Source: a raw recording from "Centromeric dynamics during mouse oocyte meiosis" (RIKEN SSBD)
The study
A collection of confocal time-lapses of mouse oocytes in meiosis, made to follow SUMO, PIAS ligases, Sgo2 and PP2A at centromeres, and centromeric cohesion.

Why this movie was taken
It is one of several recordings of oocytes expressing PP2A-B56-mNeonGreen, probably repeats. Green is that fusion; magenta is H2B-mCherry (chromosomes). The B56 isoform, genotype and any drug treatment are not stated. Single panel, maximum projection of 10 planes 2.7 µm apart, so depth is lost and objects at different heights overlap. The field is 30 µm (0.068 µm per pixel), smaller than a whole oocyte. 234 frames, about 4.3 min apart, from 0 to 1002 min; the stage at time 0 is not recorded. Images are smoothed, gamma 0.8, with one fixed contrast per channel, so a weak channel can show mostly background. Bleaching is uncorrected. Whole-field jumps are probably the microscope re-centring on the chromosomes. Three frames are missing and appear black.

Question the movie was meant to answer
Where is PP2A-B56 relative to the chromosomes over the recording, and do its level and distribution change?

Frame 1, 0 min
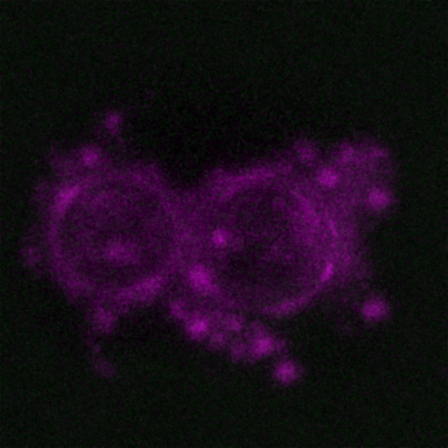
The system is a mouse oocyte, still in prophase I arrest, with its chromosomes inside the nucleus (germinal vesicle). On resumption of meiosis, the envelope breaks down, chromosomes condense, a spindle forms, and homologues separate at anaphase I once separase cuts cohesin along the arms. From other work, Sgo2 recruits PP2A-B56 to centromeres, where it keeps Rec8 cohesin dephosphorylated and so protected, holding sister chromatids together until meiosis II; B56 also helps stabilise kinetochore-microtubule attachments (PMC7072534). The movie asks when PP2A-B56 reaches the chromosomes, where it sits, and whether it stays.

H2B-mCherry marks decondensed chromatin wrapped around two round bodies about 9 µm across, most likely nucleoli, with brighter clumps that are probably heterochromatic chromocentres, where centromeres cluster. These rims resemble the "surrounded nucleolus" arrangement typical of fully grown oocytes that have largely silenced transcription and are competent to mature. No individual bivalents are visible, so condensation has barely begun, if at all. PP2A-B56-mNeonGreen is excluded from the nucleus: the signal falls to about half the cytoplasmic level in a zone roughly 20 µm across that holds all the chromatin. An intact envelope is therefore still keeping the phosphatase away from the chromosomes, and no focus lies on the chromatin. Expression from injected mRNA, if used, may still be rising.

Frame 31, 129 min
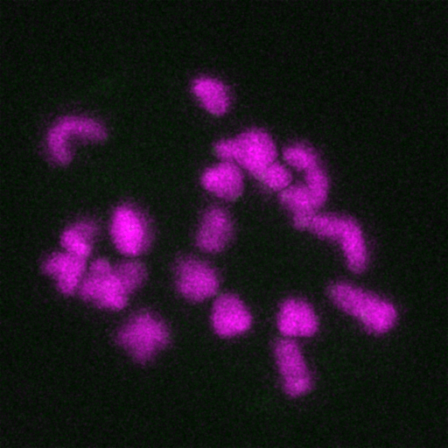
The oocyte has resumed meiosis: its nuclear envelope has failed and its chromatin has condensed into separate bivalents, paired homologues held by chiasmata. PP2A-B56-mNeonGreen itself reports the first step. Excluded from the nucleus until 13 min, it floods the whole nuclear volume by 17 min, briefly brighter there than in the cytoplasm and still with the nucleus's rounded outline. Soluble phosphatase has probably entered through a newly leaky envelope and filled a space free of yolk and organelles; a last burst of import is possible. By 22-26 min it has diluted outward, and the H2B-mCherry area has almost halved into a compact mass. This fits envelope breakdown between about 13 and 22 min under rising CDK1, which is not labelled.

The mass turned lumpy by 43 min, began resolving into bivalents by about 60 min, and spread until about 110 min as rods, hooks and compact bodies. About 20 are expected in mouse; overlap prevents an exact count. In other work, microtubules first form an apolar, ball-shaped spindle (PMC12214816), whose growth probably pushes the bivalents outward. They have not aligned on a plate, which suggests early prometaphase.

PP2A-B56-mNeonGreen forms small foci on bivalents from about 86 min, rising to about a dozen by 129 min, faint but confined to the chromosomes. Centromeric recruitment has probably begun within 70 min of envelope breakdown. Two larger, fainter patches lie on opposite sides of the set, about 24 µm apart.

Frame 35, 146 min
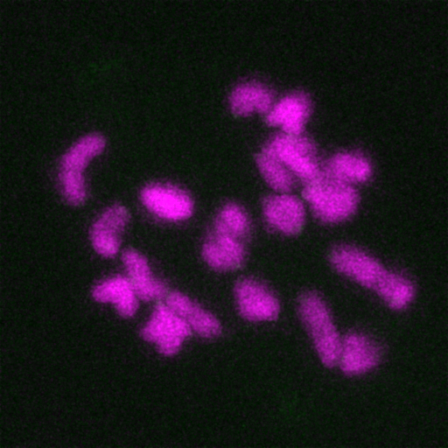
The oocyte is still in early prometaphase: its bivalents move and turn as individuals, without gathering onto a plate. One oval bivalent swings its long axis by roughly 55° and shifts about 3 µm in 17 min, while another opens from a tight hook into a shallow curve. A crowded group nearby loosens into separate rods by 142 min, yet bivalents on the opposite side bunch closer. This mixture argues against simple whole-cell drift. Probably microtubules push on chromosome arms and make brief, unstable kinetochore contacts; in other work, stable attachment in oocytes increases only gradually from late prometaphase (PMC12214816).

PP2A-B56-mNeonGreen keeps about 13-15 small foci on the bivalents, as expected of weak recruitment at centromeres, although no centromere marker confirms the site. The arms are scarcely brighter than the surrounding haze. Two faint patches persist on opposite sides of the chromosomes, about 26 µm apart and well away from them. They could be a pool at microtubule-organizing centres, but cytoplasmic clumps or autofluorescence would look the same.

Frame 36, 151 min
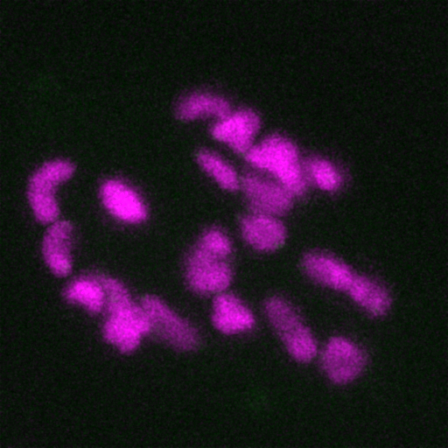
The oocyte remains in early prometaphase, with its bivalents still being sorted individually. Most share a displacement of about 2 µm, probably drift or re-centring, but relative movements remain once this is discounted. The bright oval bivalent turns by roughly 20° and ends about 8.5 µm from the central pair, up from about 5 µm, while a rod emerges from the crowded upper group. The small bivalent beside the hooked one now lies almost end to end with it, extending an arc along the edge of the set and leaving a clearer interior. In other mouse oocytes, bivalents collect as a belt around the early spindle before biorienting; this could be its start, but one interval in projection cannot distinguish it from chance rearrangement.

PP2A-B56-mNeonGreen stays in small foci that travel with the bivalents, as recruitment to a chromosomal site predicts. The two patches outside the set also shift with the chromosomes and remain about 26 µm apart, so they probably belong to the cell rather than to fixed background, though their identity remains open.

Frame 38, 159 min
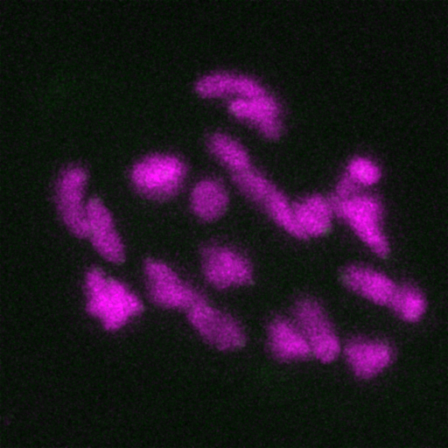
The oocyte is still in prometaphase, with its bivalents being reshuffled in changing directions. After allowing for a shared displacement of nearly 2 µm, the crowded upper group broke into three parts, mostly by 155 min: a cap-like pair, a long rod meeting a round body (probably two overlapping bivalents), and a three-lobed cluster that then drew out on one side. The central pair parted steadily, from about 2 to 5 µm, and its smaller member ended under 4 µm from the bright oval bivalent, which turned another 50°. That undoes part of the earlier separation and fits transient microtubule pushing and pulling rather than stable biorientation. Bivalents remain in the interior, and the neighbour of the hooked one now overlaps it, so a belt gains no support.

PP2A-B56-mNeonGreen is now in about 20 foci, nearly all on bivalents and many at their ends or edges, where mouse centromeres lie. Recruitment is still weak but spread over much of the set. The two patches still flank the chromosomes about 24 µm apart.

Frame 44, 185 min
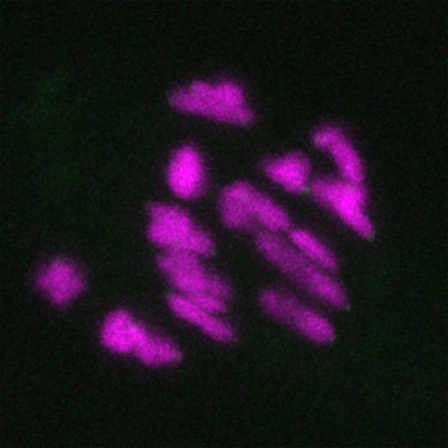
The oocyte's bivalents are now lining up with one another, which suggests that the spindle is becoming bipolar. Until about 168 min they still shuffled, but from 172 min neighbouring rods increasingly pointed along one shared diagonal. By 185 min most of them lie nearly parallel in two side-by-side stacks, some noticeably drawn out, and stragglers from the lower and outer edges have moved inward. Rotation of the whole set would not by itself make differently angled bivalents parallel. Microtubules probably pull homologous kinetochores toward opposite poles, tilting each bivalent onto the spindle axis. Alignment is incomplete: a compact bivalent lies well apart, the bright oval one stands at an angle, and a gap separates the stacks. This is organised prometaphase, not metaphase.

PP2A-B56-mNeonGreen foci sit at bivalent tips, in similar numbers on the two opposite-facing sides, and some bivalents carry one at each end. That is the pattern expected of homologous centromeres drawn toward opposite poles, and a colour-channel offset could not produce it. Centromeric recruitment is therefore likely, though the foci are faint.

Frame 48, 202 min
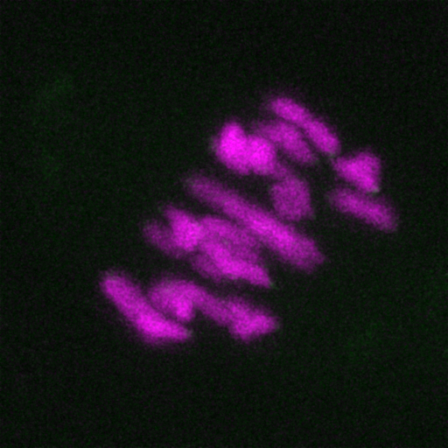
The oocyte's bivalents are congressing: the two stacks have merged into one broad band, with most rods lying across it, as expected once a bipolar spindle pulls homologous centromeres toward opposite poles. The gap between the stacks narrowed by 189 min. The isolated bivalent joined late, closing mostly between 194 and 198 min onto the lower bivalent, which had itself moved inward. The cap-like pair above had meanwhile tilted to match its neighbours. Long-range inward movement probably combines microtubule pushing on arms with kinetochore pulling. The band remains uneven, so this is late prometaphase. Its longest rod is probably two bivalents, seen end to end at 198 min.

The two faint PP2A-B56-mNeonGreen patches now flank the band roughly along the rods' axis, about 27 µm apart. That favours a spindle-pole pool, though they are diffuse and shift between frames. About 20 small foci lie on the chromosomes, at tips facing both ways, which supports centromeres under opposed pulling rather than colour-channel offset.

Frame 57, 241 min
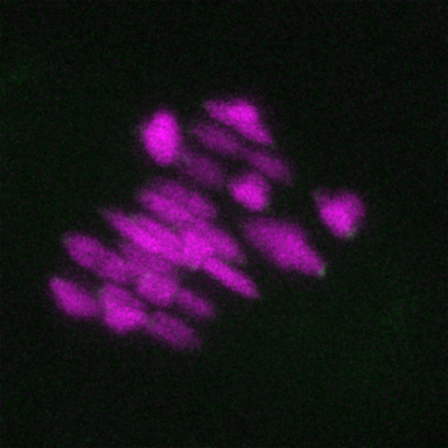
The oocyte keeps a bipolar arrangement, but its bivalents have not settled into a tight metaphase plate. In the lower half they have packed into close, nearly parallel rods, many with tapered ends, as expected when homologous centromeres are pulled toward opposite poles while chiasmata hold the pair together. A bivalent at the lower edge pulled away from about 206 min and was back against the band by 232 min. The compact one on the opposite flank rejoined its neighbours around 224 min, then separated again. The bright oval bivalent still stands across the shared axis. This back-and-forth probably reflects attachments being lost and remade, so I still read late prometaphase.

PP2A-B56-mNeonGreen keeps about 20 foci on the chromosomes, at tips facing both poles. The strongest stays on the tapered tip of one stretched bivalent from 228 to 241 min, at the point where its centromeres should be pulled. The foci are roughly as numerous as at 202 min, so recruitment is established but still weak. Both possible pole patches remain, diffuse, on either side along the rods' axis.

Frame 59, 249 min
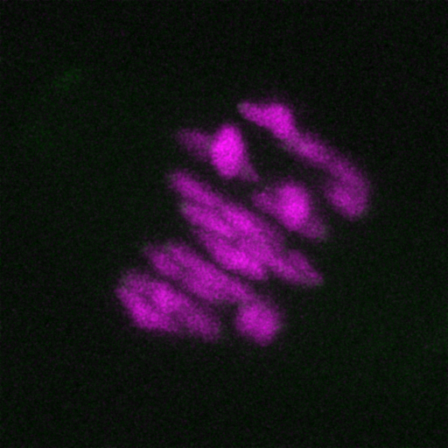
The oocyte's bivalents are drawing together again, consistent with continued congression on a bipolar spindle. The band shortens from roughly 22 to 19 µm, and the bright oval bivalent and the compact one on the opposite flank close from about 13 to under 9 µm. The rods' axis tilts by only about 4°, so shared drift and rotation in the plane do not explain it; rotation out of the plane could still superimpose bivalents in projection. The oval bivalent comes to lie across a paler rod, and a small round one appears to overlap the stretched bivalent. The compact bivalent is joined by a long rod to the cap-like pair, forming an arc with a clear gap inside, so this is still late prometaphase.

PP2A-B56-mNeonGreen remains on the stretched bivalent's tip at 245 min, then fades by 249 min, perhaps by leaving the sampled planes, while about 15 foci persist at tips facing both ways. The chromosomes as a whole are just beginning to stand out from the haze. The upper faint patch moves with the chromosomes and stays near the rods' axis, modestly supporting a spindle-pole pool; its partner is barely detectable.

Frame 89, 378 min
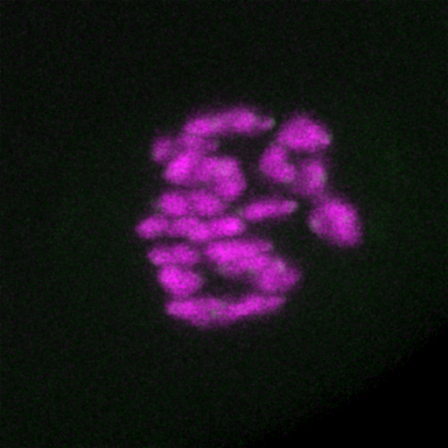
The oocyte is loading PP2A-B56 onto its chromosomes while its spindle stays bipolar. The PP2A-B56-mNeonGreen excess on the chromosomes rises about fourfold between 249 and 378 min, on the arms as well as in foci. H2B-mCherry and the surrounding haze change little, so neither bleed-through nor greater supply alone explains the rise. Foci grow from about 15 to nearly 40, at tips facing both poles and at inner sites, as expected if most centromeres now hold phosphatase. The arm pool needs another receptor: in other work Sgo2 leaves bivalent arms and concentrates near kinetochores by metaphase I (PMC5457479). A chromosome-bound partner such as KIF4A is possible.

No tight metaphase plate forms and homologues do not visibly separate. Bivalents packed closest at about 292-314 min, then loosened into a stack of mostly parallel rods with a group offset along one flank, which persists from 335 to 378 min, so poleward forces there are probably still unbalanced. Between 357 and 378 min most rods turn together by about 30°, so the whole spindle probably rotated.

Chromosome-free, signal-free space enters one corner by 314 min, ending about 8 µm from the nearest bivalent at 378 min. If this is outside the cell, the chromosomes are now near the cortex, perhaps through actin-driven migration. The possible pole patches become faint by 335 min.

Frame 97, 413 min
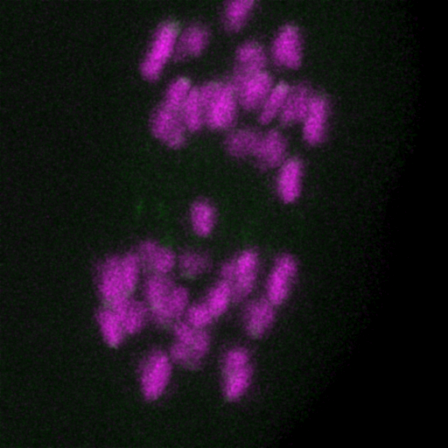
The oocyte has entered anaphase I: homologues are moving to opposite poles, and PP2A-B56 is leaving the chromosomes. The spindle first kept rotating, turning the bivalents' shared axis by about 55-60° by 400 min, with one bivalent still out on the flank. Smaller bodies moved outward at both ends by 409 min, and by 413 min two chromosome groups lay along that axis, their centres about 14 µm apart. Separase has probably cleaved arm cohesin, releasing chiasmata. No tight plate formed first; in other work the oocyte checkpoint is less stringent than in somatic cells (PMC12214816). One small chromosome lags in the midzone, its fate still open. The axis runs roughly parallel to the probable cortex in projection.

PP2A-B56-mNeonGreen on the chromosomes is strongest at 400-404 min, with 40-50 foci, then its excess over the haze falls by about half by 413 min, much more than H2B-mCherry does. Anaphase probably weakens its chromosomal binding as kinases lose activity. Foci remain on pole-facing tips of both groups, fitting centromeres that lead while retaining enough phosphatase to protect sister cohesion. New faint midzone patches suggest that some PP2A-B56 is moving to the central spindle.

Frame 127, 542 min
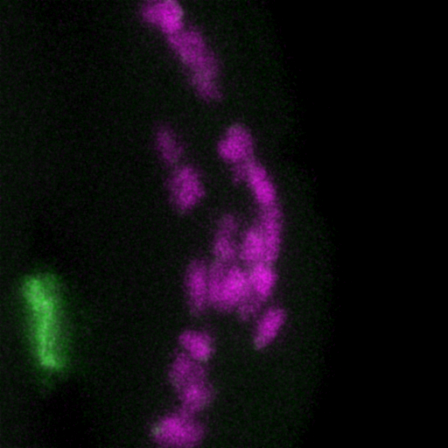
The oocyte has completed homologue segregation and is dividing, and PP2A-B56 has moved from the chromosomes to the central spindle. From 417 to 430 min PP2A-B56-mNeonGreen appears as dozens of bright foci, about 1 µm each, scattered between the separating sets; they probably mark bundles of overlapping midzone microtubules. By 434 min they have gathered into an 8 µm oval with a strong rim, the sets are over 20 µm apart, no laggard remains in the midzone, and the division axis points toward the cortex, as polar body extrusion requires. The oval narrows to a bar about 2 µm wide and 6-7 µm long by 542 min, flanked by dark clefts, as expected when a furrow squeezes the central spindle into a midbody. In other work, loss of BubR1 sites in anaphase may redirect PP2A-B56 to KIF4A there (PMC12357305).

The imaging follows the set on the cortical side, probably the polar body's. By 434 min its PP2A-B56 excess is about a quarter of the pre-anaphase level. These chromosomes pack tightly by 443-456 min, then spread along the cell margin past both ends of the field by 542 min, still condensed, without forming a metaphase plate. Foci return on them by 477 min and are clearest at 490-520 min, about 15-20, so some centromeric phosphatase re-binds or becomes visible again.

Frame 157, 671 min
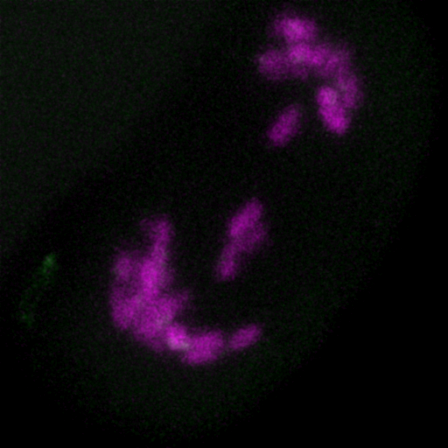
The oocyte is finishing the separation of its polar body, and the midbody is losing PP2A-B56. The fusion stays strong there until 602 min while its outline opens from a bar to an oval about 7 by 5 µm, probably because a disc-like midbody tilts in projection. It then loses most of its brightness within about 15 min and is a faint 5 µm strip by 649-671 min, lying in the dark cleft between the two cells. The neighbouring oocyte's haze does not fade, so bleaching is unlikely; midbody disassembly, perhaps with abscission, fits best, although part may have left the sampled planes.

The polar body's chromosomes pull apart into unequal groups, with a few left between them. A deep indentation cuts into the cell between the groups from about 570 to 615 min, then smooths out by about 650 min. This resembles an abortive furrow, or strong cortical deformation that carries the chromosomes. No plate came first, so it does not look like anaphase II. The cell, over 30 µm long, seems large for a polar body. About 7-16 weak centromeric foci remain on its chromosomes.

The oocyte's own chromosomes graze the edge of the field near 574-591 and 617-630 min, and at 587 and 617 min they carry PP2A-B56-mNeonGreen too.

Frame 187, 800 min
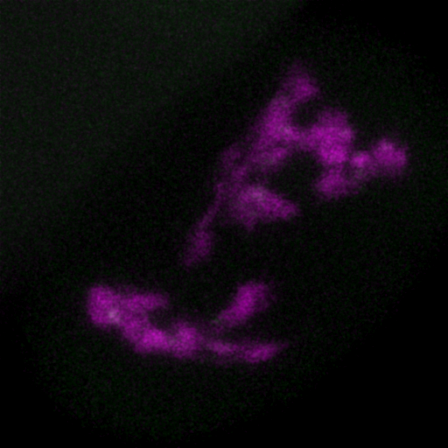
The polar body's chromosomes are regrouping without a metaphase II plate. Those nearest the oocyte stretch into a streak along that side of the cell by 714 min and nearly detach from the lower group by 735 min, with a faint chromatin strand still between them at 757 min. The streak is clear of the lower group by 770 min and joins the upper group between about 787 and 800 min. Meanwhile the lower group flattens into a band, gathering in a rod that lay between the groups. Exchange between groups fits poorly with anaphase II. Stretched chromatin suggests pulling, perhaps by disorganised microtubules or cortical flow, neither of which is labelled. Edges look more blurred at 800 min, which could be early decondensation, but overlap or focus could do the same.

PP2A-B56-mNeonGreen persists on the midbody remnant, faint at the edge of the field, until about 744 min, when it is last in view, so its later loss cannot be followed. The chromosomes keep roughly ten weak foci, with no sign of new recruitment.

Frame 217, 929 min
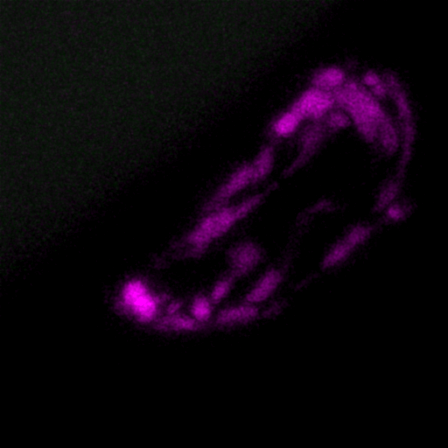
The polar body has probably lysed: between 899 and 903 min, a single frame interval, it loses its diffuse PP2A-B56-mNeonGreen haze, while the haze in the adjoining oocyte persists unchanged. Bleaching or lost focus would not spare only the oocyte, so soluble protein most likely leaked through a ruptured membrane. The chromosomes sharpen slightly at the same step, and their arrangement is almost frozen from 907 to 929 min, as expected once cytoskeletal forces stop. Polar bodies commonly degenerate.

Before that, from 821 to 886 min, the two chromosome groups drew out into rods and thin strands, forming an incomplete loop about 25 µm long around a chromatin-poor interior. The haze then still reached several µm beyond its lower end, so the loop did not simply trace the cell edge. Cytoplasmic flow or a swelling vacuole could have stretched it. One end compacted into a bright clump, possibly pyknotic.

The last PP2A-B56 foci fade while the cell is still intact: about six remain at 821 min, one or two by 856-873 min and none by 890 min. The phosphatase therefore left, or was lost from, the centromeres before the membrane failed.

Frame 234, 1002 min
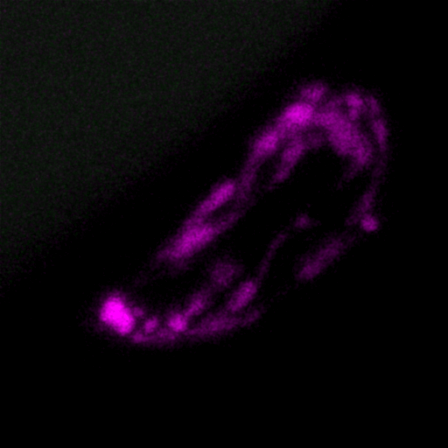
The polar body shows no sign of life in this interval, which supports the lysis inferred at 929 min. Its chromatin keeps the same looped arrangement for another 73 min: the whole set drifts by under 2 µm, but distances between the bright clump, the far dot and the top of the loop, about 18-21 µm, stay within about 3%. Strands that dim near 976 min and return afterwards probably left and re-entered the sampled planes. With no active cytoskeleton apparent, nothing rearranges the chromosomes, while H2B-mCherry, locked into nucleosomes, stays after soluble protein has leaked out. The chromatin has not visibly broken down further.

The PP2A-B56-mNeonGreen haze stays in the neighbouring oocyte and does not return to the polar body, as expected if the membrane remains open. No specks reappear on the chromatin. The oocyte's own chromosomes are outside the field in this interval, so it cannot show how much PP2A-B56 they carry in metaphase II.

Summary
A mouse oocyte segregates homologues in meiosis I by releasing arm cohesion while sisters stay joined at centromeres; in other work, Sgo2-recruited PP2A-B56 protects that centromeric cohesin. This oocyte began in prophase I arrest, with PP2A-B56 excluded from a nucleus holding chromatin around probable nucleoli. PP2A-B56 flooded the nucleus at 17 min and the chromatin collapsed by 22 min, marking envelope breakdown; bivalents resolved around 60-70 min. They shuffled individually until about 168 min, then aligned with one another by 185 min as the unlabelled spindle probably became bipolar. Attachments seemed to be lost and remade, and no tight plate formed. The bivalents' shared axis rotated before anaphase I, visible at 409-413 min. PP2A-B56 then gathered from scattered midzone foci (417-430 min) into one oval by 434 min, when the sets were over 20 µm apart; this narrowed into a midbody bar by 542 min and dimmed sharply after 602 min. The followed cell, probably the polar body, spread its chromosomes without a plate, was transiently indented, and probably lysed between 899 and 903 min.

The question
The movie answers it largely for meiosis I. PP2A-B56-mNeonGreen was nuclear-excluded at first, then formed faint chromosomal foci from about 86 min (about 13 at 129 min, about 20 by 159 min). From 185 min these lay at tips facing both poles, consistent with centromeres. From about 250 min the fusion also built up along whole chromosomes, about fourfold by 378 min, while H2B and the haze changed little; it peaked at 400-404 min with 40-50 foci. At anaphase this chromosomal signal halved within 10 min, leaving pole-facing foci, and the strongest pool became the central spindle and midbody (421-602 min). Polar-body foci returned weakly by 477 min and were gone by about 890 min. Absolute centromere levels cannot be given without a centromere marker, and display levels are not linear. The oocyte's own chromosomes only grazed the field near 587 and 617 min, carrying the fusion. Three sister recordings that keep the oocyte in view repeat the rise and the anaphase drop, then show far stronger chromosomal PP2A-B56 after meiosis I, which this polar body never shows.

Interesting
1. PP2A-B56 moves from chromosomes to the central spindle at anaphase I. Its loading onto whole arms before anaphase, and its drop within 10 min, are fairly certain; the receptors are a guess. In other work KIF4A binds both chromosomes and B56 and may capture it in the anaphase midzone (PMC12357305). Endogenous B56 staining would exclude overexpression; mutating its LxxIxE-binding pocket, then acutely inhibiting PP2A after anaphase onset, would test recruitment and function.

2. Anaphase began without a tight plate, with a bivalent still out on the flank shortly before and a laggard at 413 min. The checkpoint may have tolerated imperfect attachment, or tagged PP2A-B56 may have weakened it. The arrangement is clear, the cause uncertain. Mad2 imaging, cold-stable microtubule staining, chromosome counts and oocytes expressing mNeonGreen alone would help.

3. The probable polar body stretched its chromosomes into a loop, lost its PP2A-B56 foci, and then apparently lysed within one 4-min interval. Cytoplasmic flow, cortical forces or a swelling vacuole could stretch them. Lysis is likely, because only this cell lost its haze; the force is unknown. A membrane-impermeant dye, actin and tubulin reporters, and lower light exposure would test lysis, force and phototoxicity.

